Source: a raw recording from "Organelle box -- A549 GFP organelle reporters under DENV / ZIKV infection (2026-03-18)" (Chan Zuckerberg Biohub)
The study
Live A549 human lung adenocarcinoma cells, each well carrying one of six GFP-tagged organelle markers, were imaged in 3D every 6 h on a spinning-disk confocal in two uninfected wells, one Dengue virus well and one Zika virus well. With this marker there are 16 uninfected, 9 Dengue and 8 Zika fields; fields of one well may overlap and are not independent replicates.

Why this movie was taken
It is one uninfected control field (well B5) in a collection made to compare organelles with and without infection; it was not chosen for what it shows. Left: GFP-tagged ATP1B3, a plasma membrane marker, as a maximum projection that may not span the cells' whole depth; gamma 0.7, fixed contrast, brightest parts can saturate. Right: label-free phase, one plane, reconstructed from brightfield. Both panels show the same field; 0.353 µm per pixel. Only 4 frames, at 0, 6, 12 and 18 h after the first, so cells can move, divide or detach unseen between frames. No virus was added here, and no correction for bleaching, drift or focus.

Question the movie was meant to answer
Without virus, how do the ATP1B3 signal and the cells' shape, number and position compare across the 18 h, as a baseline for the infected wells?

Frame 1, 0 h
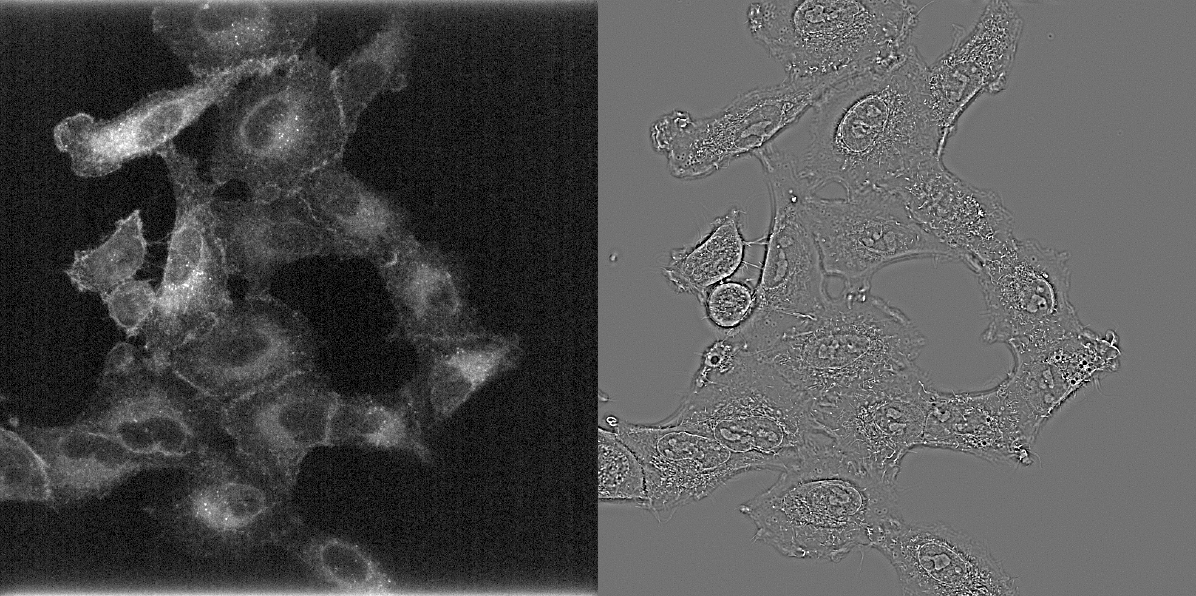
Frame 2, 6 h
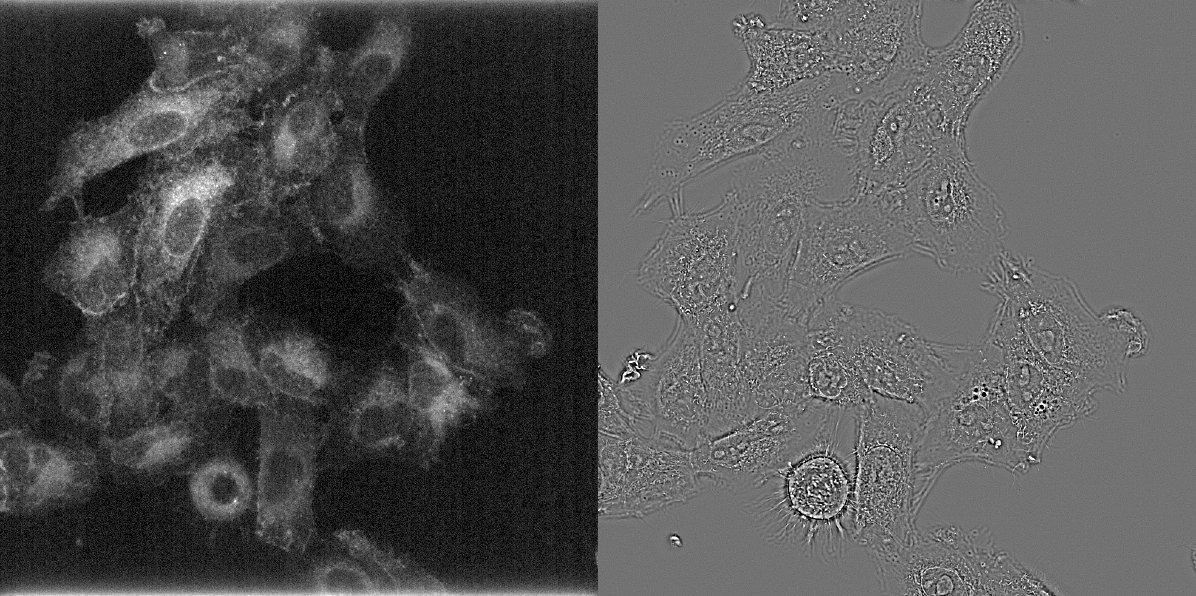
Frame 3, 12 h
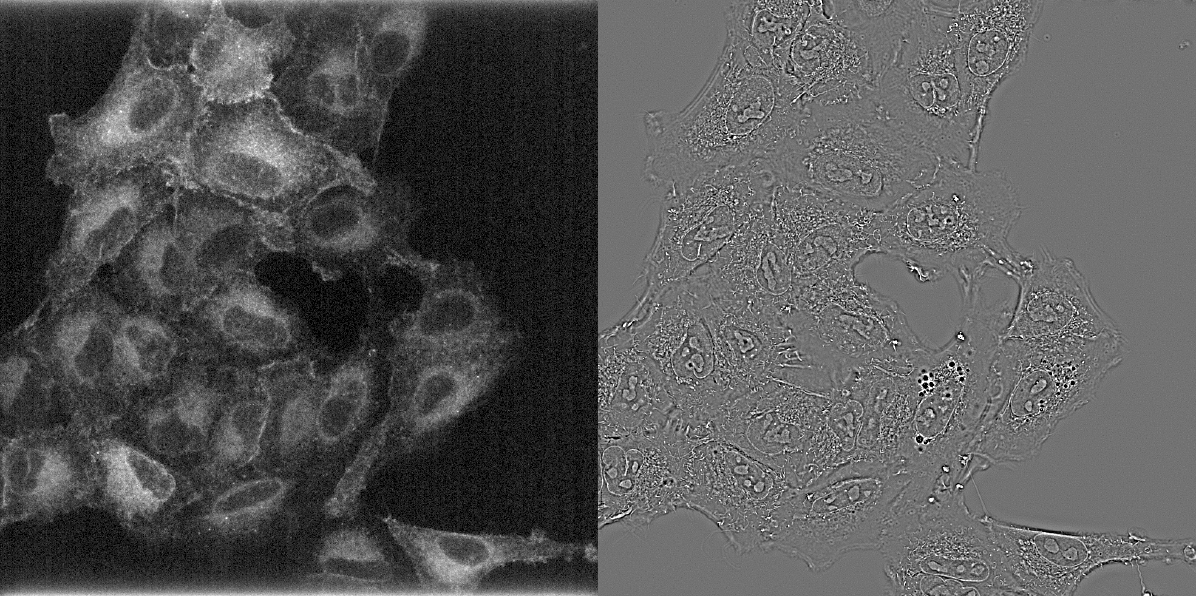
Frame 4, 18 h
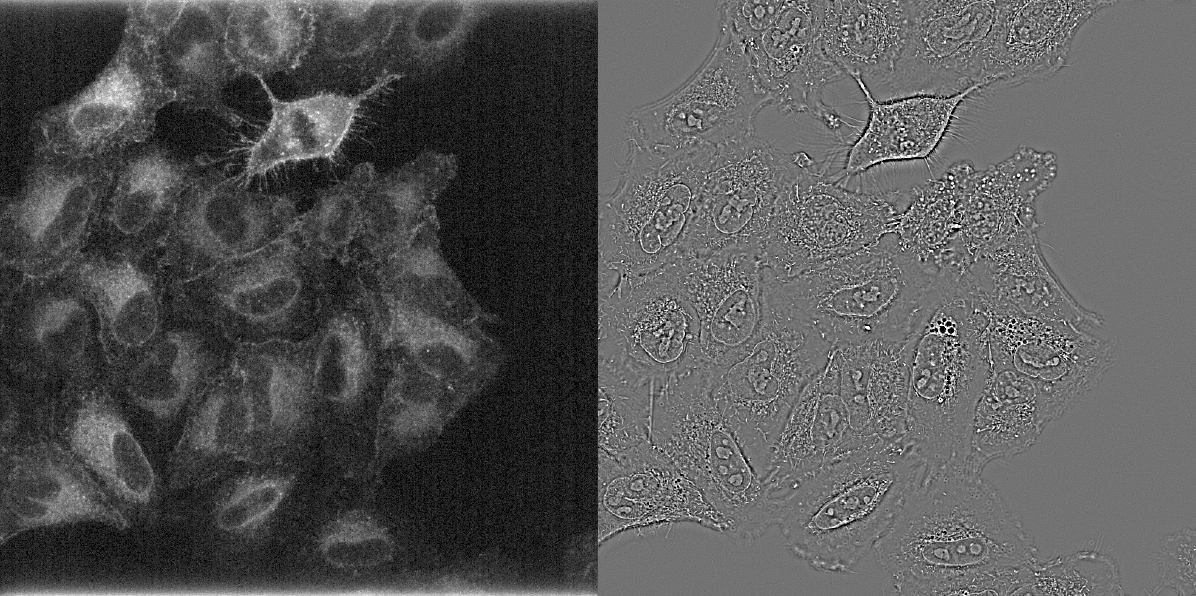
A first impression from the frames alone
A probable metaphase cell stays angular and tethered, with ATP1B3 puncta gathered on both sides of the dark bar. Seen: the most strongly labelled cell at 18 h is polygonal, with long corner tethers and many fine fibres. It has a dark central bar, bright puncta clustered on both sides of it, and no clear interphase nucleus in phase. Established: chromosomes and spindle exclude most endomembranes, endosomes and Golgi fragments can gather near spindle poles, and mitotic cells usually round up. Inference: the cell is in mitosis with rounding limited by remaining adhesion, and part of its internal ATP1B3 pool is partitioned toward the two poles. The 6 h round cell showed a thick ring without such clear two-sided clusters, so internal ATP1B3 may be arranged differently by stage or shape.

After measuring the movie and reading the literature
Lung cell probably dividing while still angular
One uninfected lung cancer cell appears to be lining up its chromosomes for division while still angular and tethered, and its tagged membrane protein is brighter around the chromosomes, but a fair test did not show it gathered specifically toward two poles.

The tests that this claim most needs, a z-stack plus DNA, spindle and endosome markers and minute-scale imaging, cannot be run on these files. The one fair test that could be run went against the 'two poles' part.

Most cells round up to divide, leaving retraction fibres, and keep internal membranes off their chromosomes (established). In 1 of 1 target cell, at 18 h, the body is angular, tethered and fringed with fibres in GFP and phase. Its aspect ratio is 1.78, against 1.05 and 1.16 for two round cells. A dark bar of 15.1 x 6.1 um crosses it. Phase shows no nuclear outline, and coarse texture in the bar. I infer late prometaphase or metaphase, about 88% likely. A second dark patch in the cell is a caution.

ATP1B3 is bright on both flanks, peaking 5.6 and 7.1 um from the bar, and the near-bar excess survives matching for distance to the cell edge (0.43 against 0.32). But it is nearly as bright beyond the bar's ends: side/end is 1.11, against 0.92-1.09 in 5 comparison cells. My earlier 1.52 came from a strip that left the cell. Puncta are not clearly clustered once the empty bar is excluded (13 of 17, p = 0.056), and there is no single polar focus. Flanks are more balanced than around 12 interphase nuclei (0.82 against 0.12-0.67), but comparison cells are equally balanced (0.83-0.88). The simplest account is a bright surround divided visually by an elongated plate.

The GFP image is a maximum projection: surface folds and thickness could add to the bright surround, and it hides whether the bar runs through the cell's depth. Averaging does not explain it, saturation is negligible, and 6 h sampling means that a cell partway through normal rounding would look the same. So restraint by adhesion is untested. The 6 h round cell may be an end-on plate or an earlier stage; one cell of each kind decides nothing.

Angular mitotic-looking cells occur in 2 of 5 other movies, one uninfected and one from the Dengue well, so the shape is not unique.

The record reports none of this and has no paper. Incomplete metaphase rounding with the spindle along the long axis is published (PMC12193269); here the bar normal lies within 8 degrees of that axis. Polar recycling endosomes are also published. Only the ATP1B3 label in A549 is unreported in my one search. This is an ordinary mitotic cell, useful as a baseline note.

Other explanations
1. Normal cell partway through rounding, with no special adhesion limit: fits equally or better, as fibres and tethers are what edge retraction leaves; about 55%, and shares the mitotic reading.
2. Contracting interphase cell with a narrow nucleus: partly detached cells also round with retraction fibres (PMC10165398, abstract). Against: bar of 71 um2 without nuclear outline or nucleoli. About 10%.
3. Bright surround due to thickness or surface folds in the projection. For: compact cell, no z-stack. Against: near/far excess survives edge-distance matching, though edge distance is only a proxy for thickness. About 30% as the main cause.
4. 'Two-sided' appearance created by an elongated dark bar in an evenly bright surround. For: side/end 1.11 and puncta p = 0.056 once the bar is excluded. About 65%, as the account of the two-sidedness.
5. Viewing angle as the reason why the 6 h round cell differs: an end-on plate or prometaphase gives a dark disc in a ring. One cell of each; cannot be decided.
6. Saturation or display artefact: under 2%.

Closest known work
Nearest for shape: PMC12193269 (passages opened). Some cells fail to round fully, keep a metaphase aspect ratio above 1.2, and their spindles follow the long axis. Same: aspect ratio 1.78 and 8 degrees here. Differs: FAK-null, HeLa and NIH/3T3 cells, with time-lapse.
Nearest for membrane: PMC4756281 (passages opened), a review: recycling endosomes concentrate around the two poles. Differs: Rab markers, and polar clustering is not established here.
PMC6163544 (passages opened): RAB5 vesicles cluster at poles in prophase and populate the spindle in metaphase, in U2OS.
PMC9106588 (passages opened): focal adhesion disassembly is needed for rounding and retraction fibres; mechanism untested here.
Not opened, abstracts or openings only: PMC10104879, PMC10165398, PMC3924242, PMC2198941.
PMC3763371 (opened): the searched words gave no match.
One search for ATP1B3 in mitosis found no report of its mitotic localisation. Left as new: only the label in this cell line.

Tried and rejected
- Automatic segmentation spilled out of several interphase nuclei; those values were replaced by hand-placed ellipses.
- The side/end ratio of 1.52 was withdrawn: one end strip left the cell. In-cell pixels only gave 1.11.
- Puncta clustering was significant only while the empty bar stayed in the null.
- A single polar focus along the bar was sought and not found.
- In the comparison cells, too few pixels lay far from the dark centre for edge-matched testing except in DENV_8 (0.46/0.42, 0.42/0.35, 0.38/0.33 near/far) and one bin of uninfected2_1 18 h (0.265/0.257). Their stage is judged by eye, and that of uninfected2_1 12 h is doubtful.
- The cell could not be traced from 12 h across the gap.
- Not possible here: z-stack, DNA, tubulin, Rab11 or Golgi markers, short-interval imaging.

